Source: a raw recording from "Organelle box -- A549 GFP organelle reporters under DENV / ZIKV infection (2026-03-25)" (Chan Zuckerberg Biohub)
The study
Live human lung adenocarcinoma A549 cells, each well carrying one GFP-tagged organelle marker (NPM1, H2BC21, ACTB, SLC3A2 or G3BP1), were imaged in 3D every 6 h on a spinning-disk confocal, in two uninfected wells, one Dengue virus well and one Zika virus well per marker.

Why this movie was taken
It is one field of many in a systematic collection of organelle reporters with and without virus, and was not chosen for what it shows. It comes from Zika well D2 (9 fields filmed with this marker; fields may overlap and are not independent replicates). Left: GFP-tagged H2BC21, a histone marking chromatin, as a maximum projection that may miss part of the cells' depth; gamma 0.7, and the brightest parts can saturate. Right: label-free phase reconstructed from brightfield, one plane. 0.353 µm per pixel. There are only 4 frames, at 0, 6, 12 and 18 h after the first; virus was added a few hours before filming, at an unstated dose. No channel reports which cells are infected. Cells can move, divide or detach unseen between frames. Bleaching, drift and focus are not corrected.

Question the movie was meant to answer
In a well given Zika virus, what happens, if anything, to chromatin appearance, cell shape and cell number over 18 h, to be compared with uninfected wells?

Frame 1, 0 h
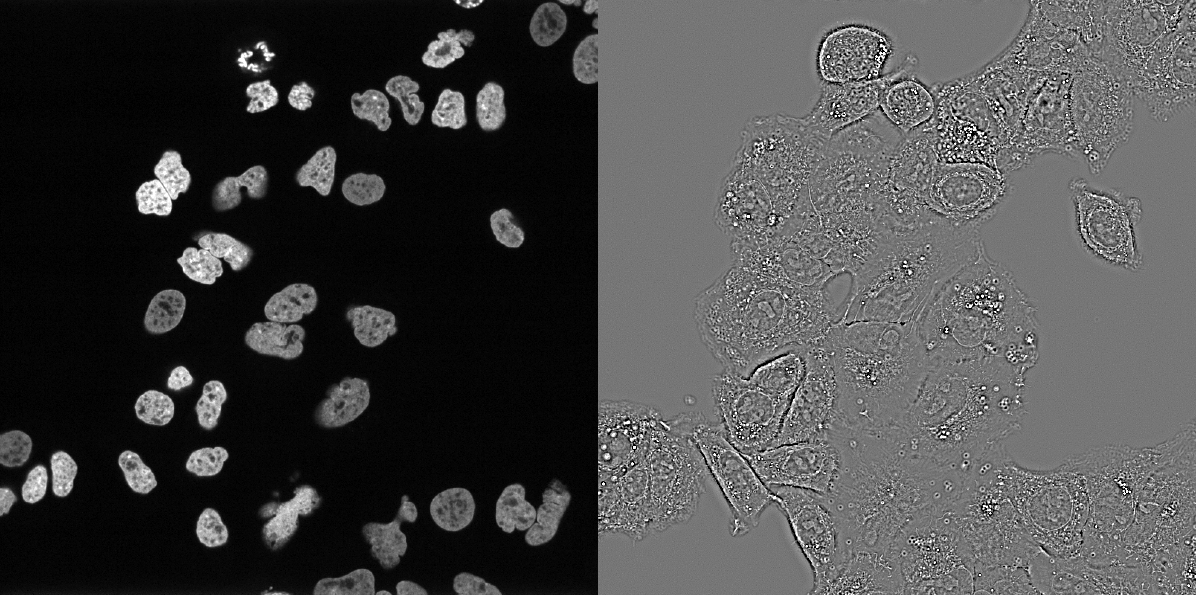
The chromatin of these A549 lung carcinoma cells is reported by GFP-tagged H2BC21, a core histone built into nucleosomes, so the signal follows DNA packing. Most cells are in interphase: their nuclei hold fine-textured chromatin with brighter compact foci and dark holes, most of them probably nucleoli, which contain little histone. One cell near the top has entered mitosis, its chromatin condensed into a broken ring typical of prometaphase, and in phase it has rounded up as dividing cells do. Just below it and in the left island lie small, bright, compact nuclei of 70 to 80 µm², about half the usual area, which probably belong to cells that have recently divided. So at least part of the population is cycling.

Zika virus is known to copy its RNA in the cytoplasm on remodelled ER membranes, often beside the nucleus. It could therefore change chromatin indirectly, through nuclear deformation, stress, cell-cycle effects or death.

Most cells are spread in cohesive islands with cell-free ground between them, and many carry cytoplasmic granules or vacuoles. Several nuclei are notched, lobed or kidney-shaped, and a few near the bottom have ragged outlines or small chromatin fragments alongside. Virus was added only a few hours ago, whereas in other cell lines large perinuclear viral compartments appear at about 12 to 16 h (PMC5915449, PMC10754076), so faulty earlier divisions, crowding or ordinary irregularity explain these shapes better. Uninfected wells at this time also hold notched nuclei. This is still not a pre-virus baseline, and no cell can be called infected.

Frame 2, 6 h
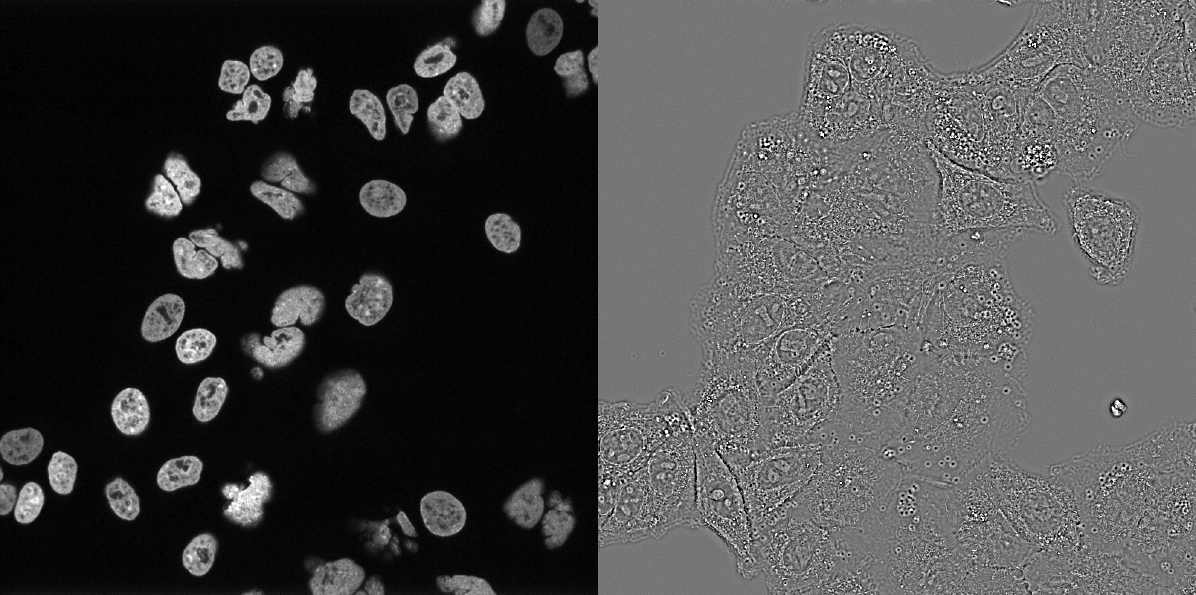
The dividing cell at the top has probably finished mitosis: its condensed ring is gone, and two smooth interphase nuclei sit side by side in flattened cytoplasm. Six hours is ample for segregation, decondensation and respreading, so any virus present has not stopped division here. A small compact nucleus in the left island has probably doubled its projected area, from about 74 to 157 µm², as expected of an early-G1 nucleus decondensing and importing protein.

Not every recent division seems to have ended cleanly. Beside the new pair, where a rounded cell held a compact nucleus at 0 h, there is now a lumpy nucleus with smaller chromatin bodies alongside, as missegregated chromosomes wrapped in their own envelopes would give. Near the bottom, the nucleus that was lobed and necked at 0 h shows only as dim pieces, and another is ragged and bright.

Other nuclei look cleft or featureless, including the central pair, but this cannot be read as spreading deformation: many nuclei are incompletely captured in depth now, and uninfected wells look just as soft at 6 h. By outline, irregular nuclei are no commoner than before. The islands stay cohesive and spread slightly, and nuclear number is almost unchanged, in the low to mid forties, so there is neither obvious loss nor clear growth. Nothing here points to Zika.

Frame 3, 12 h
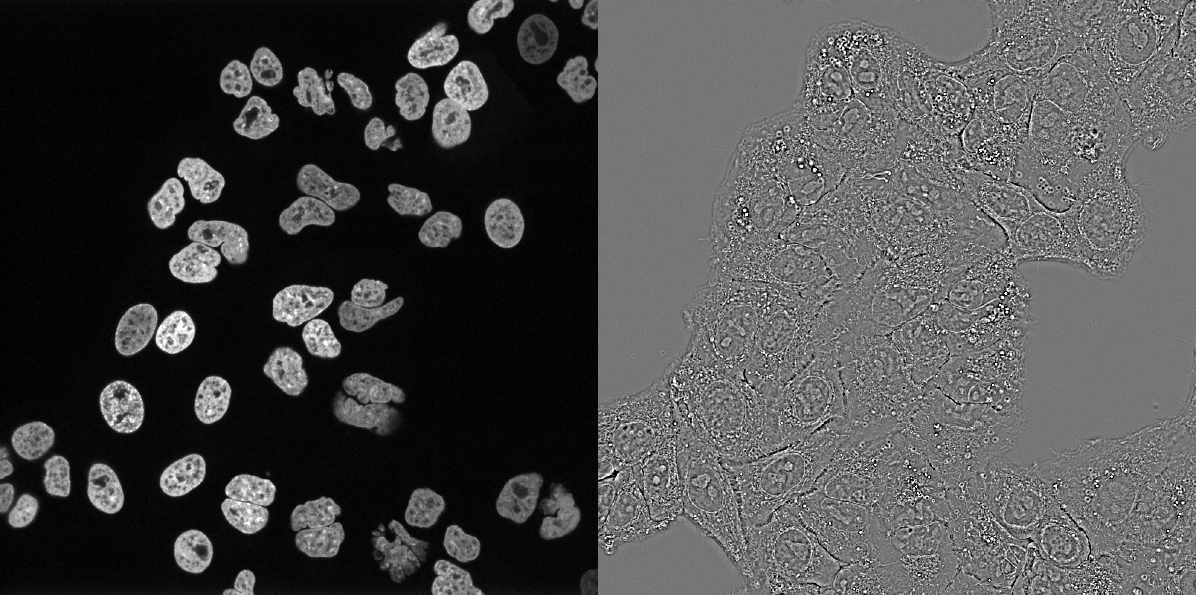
The cells have kept proliferating. Near the island's right edge, single oval nuclei at 6 h have given way to pairs of smaller ones, and the large round nucleus near the bottom, about 220 µm², is similarly replaced by two of about 130 and 160 µm². These are probably daughters of divisions completed unseen, though migration could account for some, and nuclear number has risen modestly, to the low fifties. The lone cell on the right now touches the island. Its nucleus has hardly moved but has grown from about 150 to 210 µm² as the cell flattened, so contact came mainly from the island's edge advancing and the cell spreading.

The central nuclei that looked cleft or blurred at 6 h are now mostly smooth and finely textured, which fits incomplete capture in depth then rather than damage that has healed. The bright ragged nucleus lower down is replaced by a closely apposed pair.

Abnormal chromatin does persist in a few cells. Where the dim pieces lay near the bottom, a nucleus is now seen clearly as a frayed cluster of strands and fragments, probably the same nucleus. The lumpy nucleus near the top still has small chromatin bodies beside it, and one at right centre trails a long tail. Faulty mitosis, early death or mechanical constriction are all plausible, and nothing here identifies Zika as the cause.

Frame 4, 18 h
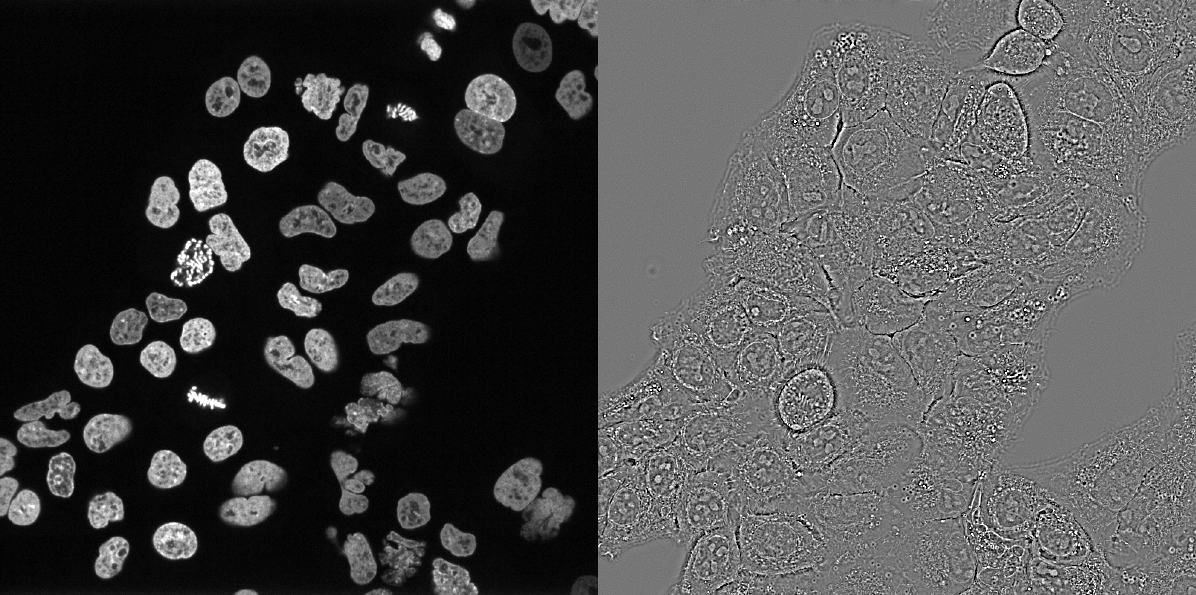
The cells are still actively cycling, now caught at successive stages of mitosis. In the left island, one nucleus has condensed its chromatin into separate threads and dots, many along the nuclear rim (late prophase or early prometaphase). A cell below has aligned its chromosomes into a metaphase plate and rounded up, and another rounded cell near the top has probably done the same. At the top edge, two compact chromatin masses about 10 µm apart lie in adjoining rounded cells, consistent with telophase. This spread argues against a complete mitotic block, though not against delay, and nuclear number has risen again, to about sixty. Uninfected wells also hold several mitotic cells at this time, so the burst of division is not peculiar to the Zika well.

Abnormal nuclei persist alongside. The frayed nucleus near the bottom has lasted at least six hours, and probably twelve judging by its position, without collapsing into dense apoptotic balls, which makes rapid apoptosis less likely. The lumpy nucleus near the top likewise keeps its satellite bodies. Nearer the frayed one, a nucleus now has several joined lobes, and the blurred pair at the island's edge looks more broken up. Envelope deformation or earlier missegregation could explain this. Perinuclear viral membranes are now late enough to be possible, but they remain a guess, because lobed and fragmented nuclei occur in uninfected wells too.

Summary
H2BC21, built into nucleosomes, reports how A549 cells pack their DNA: loosely textured in interphase, fully condensed for mitosis. At 0 h most cells were in interphase within cohesive islands, one was in prometaphase, and a few compact nuclei suggested recent divisions. By 6 h two interphase nuclei lay where the prometaphase cell had been, so it had probably divided. Pairs of smaller nuclei suggest further unseen divisions by 12 h. At 18 h cells were caught in late prophase or prometaphase, at metaphase and probably in telophase. Nuclei numbered in the low to mid forties at 0 and 6 h, the low fifties at 12 h and about sixty at 18 h, though migration across the field edges could contribute. The islands spread, with no widespread rounding or detachment. Lobed and ragged nuclei were present from 0 h. Many nuclei looked softer at 6 h, but so did those in uninfected wells, which points to incomplete capture in depth. Zika is known to replicate on perinuclear ER membranes, which could deform nuclei, but no frame shows those membranes or which cells are infected.

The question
Chromatin in most cells kept ordinary interphase texture, with irregular outlines in a minority at every time and no steady trend. Cells stayed spread and cohesive, rounding mainly for mitosis. Cell number rose after 6 h, so neither mass death nor a complete mitotic block occurred; slower cycling or a few deaths could be missed. In three uninfected fields from two wells, cells also divided, stayed cohesive and included lobed nuclei. Automatic counts rose about 1.6- to 1.9-fold there over 18 h, against about 1.4- to 1.9-fold in three Zika fields. These ranges overlap, and the Zika fields began denser. No clear Zika effect is therefore shown, nor is a small one excluded: there is one Zika well, no infection marker or pre-virus frame, and few cells may be infected. Survival is not surprising, since wild-type A549 cells kept their confluency through six days of low-dose Zika infection in other work, protected by RIG-I and interferon (PMC7349056).

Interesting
1. Ragged nuclei can last. The frayed nucleus near the bottom persists from 12 to 18 h, and its position matches dim pieces at 6 h and a necked, lobed nucleus at 0 h. A lumpy nucleus near the top keeps small chromatin bodies from 6 to 18 h, after a compact, perhaps newly divided, nucleus at 0 h. I am fairly sure they persist; missegregation is likelier than rapid apoptosis, but unproved. By eye, finely frayed nuclei appear in all three Zika fields checked, while uninfected ones show mostly lobed or multilobed nuclei; this is one Zika well judged unblinded, so confidence is low. Zika does cause faulty mitoses in neural progenitors (PMC9093132). Test: blinded scoring of all wells, then frequent 3D imaging with a lamin marker and viral-antigen staining.

2. Mitoses cluster at 18 h: about four cells, against one plain case at 0 h and none obvious at 6 or 12 h. Uninfected fields also hold several mitoses at 18 h and few at 6 h, so partial synchrony shared by the wells, or chance, is likelier than a viral delay. Numbers are small. Test: mitotic index and duration across all wells at minute-scale intervals.

3. Some nuclei hold one or a few large histone-poor areas, including a dim nucleus at upper right (12 and 18 h) and one in the left island (12 h). In the dim nucleus the phase image shows a distinct body in about the same place, which favours a large nucleolus. Whether it is normal fusion or nucleolar stress is unknown. Test: co-image NPM1 with H2B, with infection staining.

